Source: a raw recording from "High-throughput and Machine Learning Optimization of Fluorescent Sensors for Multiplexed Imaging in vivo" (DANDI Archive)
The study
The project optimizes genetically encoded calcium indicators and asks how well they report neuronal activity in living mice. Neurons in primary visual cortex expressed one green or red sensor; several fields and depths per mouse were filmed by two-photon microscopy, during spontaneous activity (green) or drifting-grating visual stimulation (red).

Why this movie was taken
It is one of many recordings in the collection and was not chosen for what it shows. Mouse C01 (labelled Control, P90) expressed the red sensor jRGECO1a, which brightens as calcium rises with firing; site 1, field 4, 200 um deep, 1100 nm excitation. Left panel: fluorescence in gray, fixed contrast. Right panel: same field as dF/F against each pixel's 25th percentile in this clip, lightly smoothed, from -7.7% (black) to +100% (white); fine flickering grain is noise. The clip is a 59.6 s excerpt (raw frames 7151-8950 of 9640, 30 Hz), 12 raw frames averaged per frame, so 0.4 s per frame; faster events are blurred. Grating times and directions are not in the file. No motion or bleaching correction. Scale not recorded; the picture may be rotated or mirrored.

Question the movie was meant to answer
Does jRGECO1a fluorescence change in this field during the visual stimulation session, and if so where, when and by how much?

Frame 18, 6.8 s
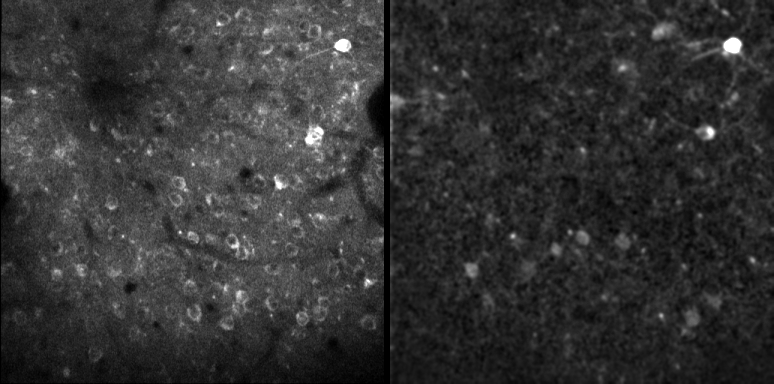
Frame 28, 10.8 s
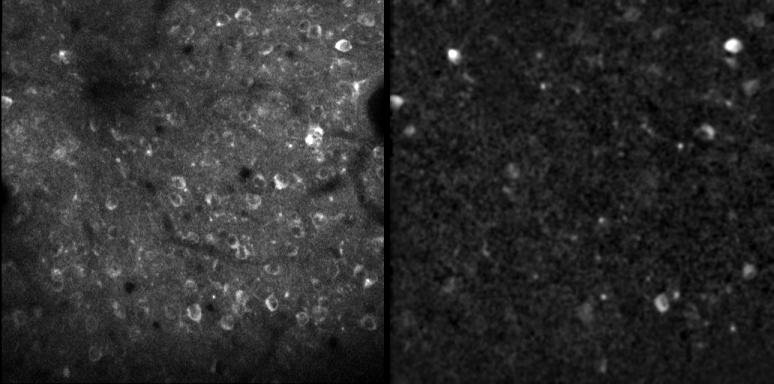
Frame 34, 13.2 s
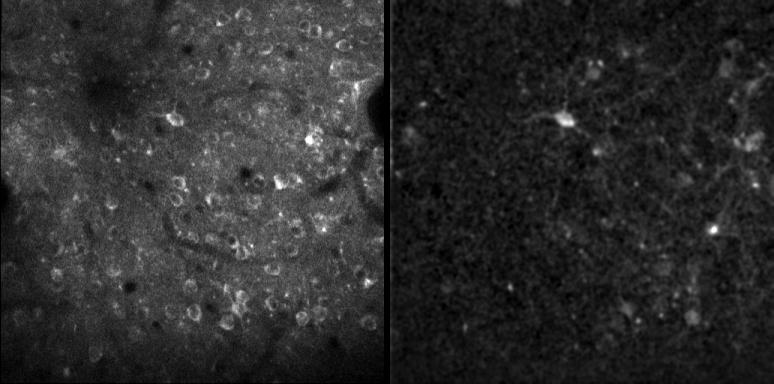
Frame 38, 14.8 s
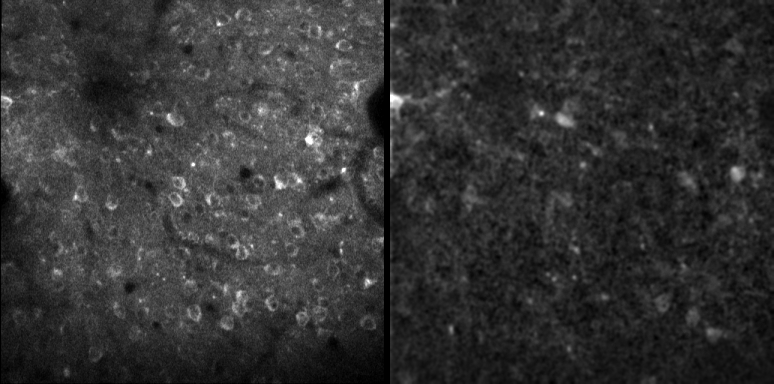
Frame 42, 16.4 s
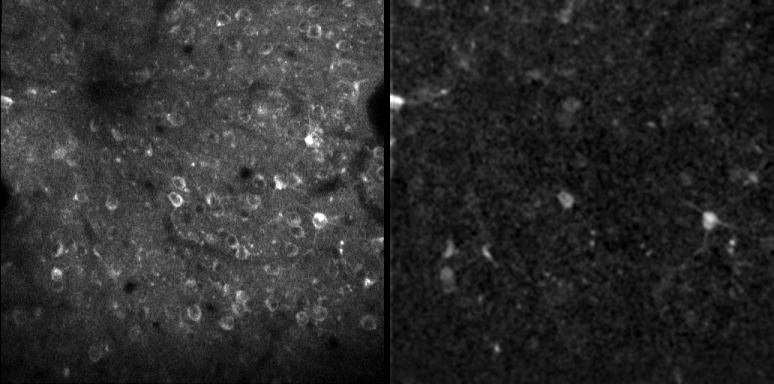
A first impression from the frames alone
A second set of cells fires about 4-5 s after the shared rises, as offset responses would. The lulls are not simply quiet. Distinct events fall about 4-5 s after a field-wide rise in several cycles: the soma-less dendritic arbor at 11.2-11.6 s, the lower cluster at 19.6 s, the lower patch at 43.2 s, the neuron with a thin process at 50.8 s and the lower burst at 59.2 s. The event at 3.2-3.6 s also fits if the cycle is extended backward. Inference: if gratings last about 4 s of an 8 s cycle, these would sit just after grating offset, and V1 is known to contain OFF-responding cells. The lull after 34.4 s shows no comparable event, and choosing events by eye could create the pattern.

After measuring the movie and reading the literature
Bursts after gratings in one movie of six
In one minute of mouse visual-cortex recording, small bursts of activity came one to two seconds after the striped pattern probably ended in six of eight pauses, but the timing was absent from five other recordings and the active spots were not clearly a separate set, so spontaneous bursting is the safer explanation.

What is missing comes first. Grating times, repeats per direction and a no-stimulus recording of this field were not available, so the cause of these events is untested. The test that could be run elsewhere came out against the claim: 0 of 5 other movies show the timing.

The events themselves are real. Neurons with processes, an arbor with no soma in the plane, and a patch of cells and neuropil brighten for one or two frames, without motion or repeated frames.

A stimulus clock can be inferred. The recording lasts 321.3 s, close to the 320 s session (40 trials, 4 s gray then 4 s grating) published for these sensors. On it, field-wide rises begin 4.4-5 s into each trial here and in two jRCaMP1b movies, slightly later in the third; the other two jRGECO1a fields follow it poorly.

Automated detection places an excess of event onsets 1.2-2.3 s after nominal grating offset: 31 events in 6 of 8 pauses, at 2.64 times the rate in the rest of the pause (p=0.009, window chosen afterwards). In 5 of 7 complete pauses the busiest frame falls there, against 2.3 expected. Against this, two pauses have none, two of eight threshold variants exceed p=0.05, 17 events come later in the pauses, and removing the reader's own frames abolishes the excess. The independent units are seven or eight pauses, not hundreds of events.

The five other movies give ratios of 0.62-1.57, none significant. An excess planted in them was recovered in 46 to 60 of 60 trials, so the absence carries weight, most in the two fields of the same mouse.

A second set of cells is not shown. Fourteen of 31 sites also respond in another grating period, against 73 of 126 grating sites (p=0.23) and 5 of 17 later-pause sites (p=0.36). The other 17 may be silent only because their preferred direction came once or not at all.

Processing could not favour a phase, but the one-minute excerpt, inspected by eye first, could produce the pattern by chance. I favour spontaneous local bursts (65%), then a delayed rebound (21%), then true OFF cells (10%). The nearest paper opened, PMC4537103, reports late V1 responses 0.4-2 s after brief flashes; a distinct delayed population after long gratings would be new, but this clip does not establish it.

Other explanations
1. Delayed rebound/late response, in any cells: about 21%. For: 1.3-2.1 s delay overlaps the 0.4-2 s late response in PMC4537103; 14/31 sites also respond during gratings. Against: 0 of 5 movies; the published stimulus was a flash of 50 ms or less in awake mice.
2. OFF responses of a distinct cell set: about 10%. For: 17/31 window sites do not exceed z 4 in another grating period. Against: proportion not different from grating sites (p 0.23) or later-lull sites (p 0.36); if gratings last 4 s, these events lag their edge about 0.8-1.2 s more than onset responses lag theirs; 0 of 5 movies. A cell tuned to one direction may have had only one chance in 60 s, so silence is weak evidence.
3. Motion, focus, display or averaging artefact making the events: under 4%. Jitter up to 0.15 px, no duplicates, arbor-shaped signals, 0 inverted events.

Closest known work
Nearest opened: PMC4537103 (passages). V1 L2/3 neurons show a late response 0.4-2 s after a flashed grating, and the flash-activated population is preferentially reactivated. Same: area, layer, delay range. Differs: flash of 17-50 ms, awake mice, patch/Fura-2, and not a second cell set. What would be new is a delayed burst after a 4 s grating in cells silent during it; this is not shown.
PMC4846379 (opened, passages): same sensors and likely protocol, anaesthetized (0.5% isoflurane + chlorprothixene); grating-evoked responses.
PMC5519560 (opened; offset terms gave no match): neuropil responses to gratings.
Abstract openings only, not opened: PMC4338011 (more correlated spontaneous V1 calcium activity under anaesthesia); PMC12369306 (rebound after optogenetic inhibition); PMC8057817 (auditory-cortex OFF responses).

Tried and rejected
First registration locked at zero; not used. One script failed. Free period fit 8.2 s (R2 0.286), little better than 8.0 s (0.27). z>6 gave one event per jRCaMP1b movie, so it was lowered to 3.5-4. ON-window event test significant only in 593 and 581, not in main (0.11), 587, 576 or 585, so the clock rests on the mean-trace fold. Sliding the window: ratios 1.31, 2.64, 2.23, 1.08, 0.59, 0.66 for starts 0.9-2.9 s, so the excess is confined to about 1.3-2.3 s.
Could processing make it? Averaging 12 frames gives 0.4 s bins, exactly 20 per 8 s, so onset times are coarse and brief events are blurred, but averaging cannot favour one phase. The 25th-percentile baseline and my removal of broad neuropil affect amplitude and wide patches. The excerpt is the real risk: only 7-8 cycles of 40, seen by eye first. It is a single optical plane, so a 'soma-less' arbor may belong to a cell above or below.

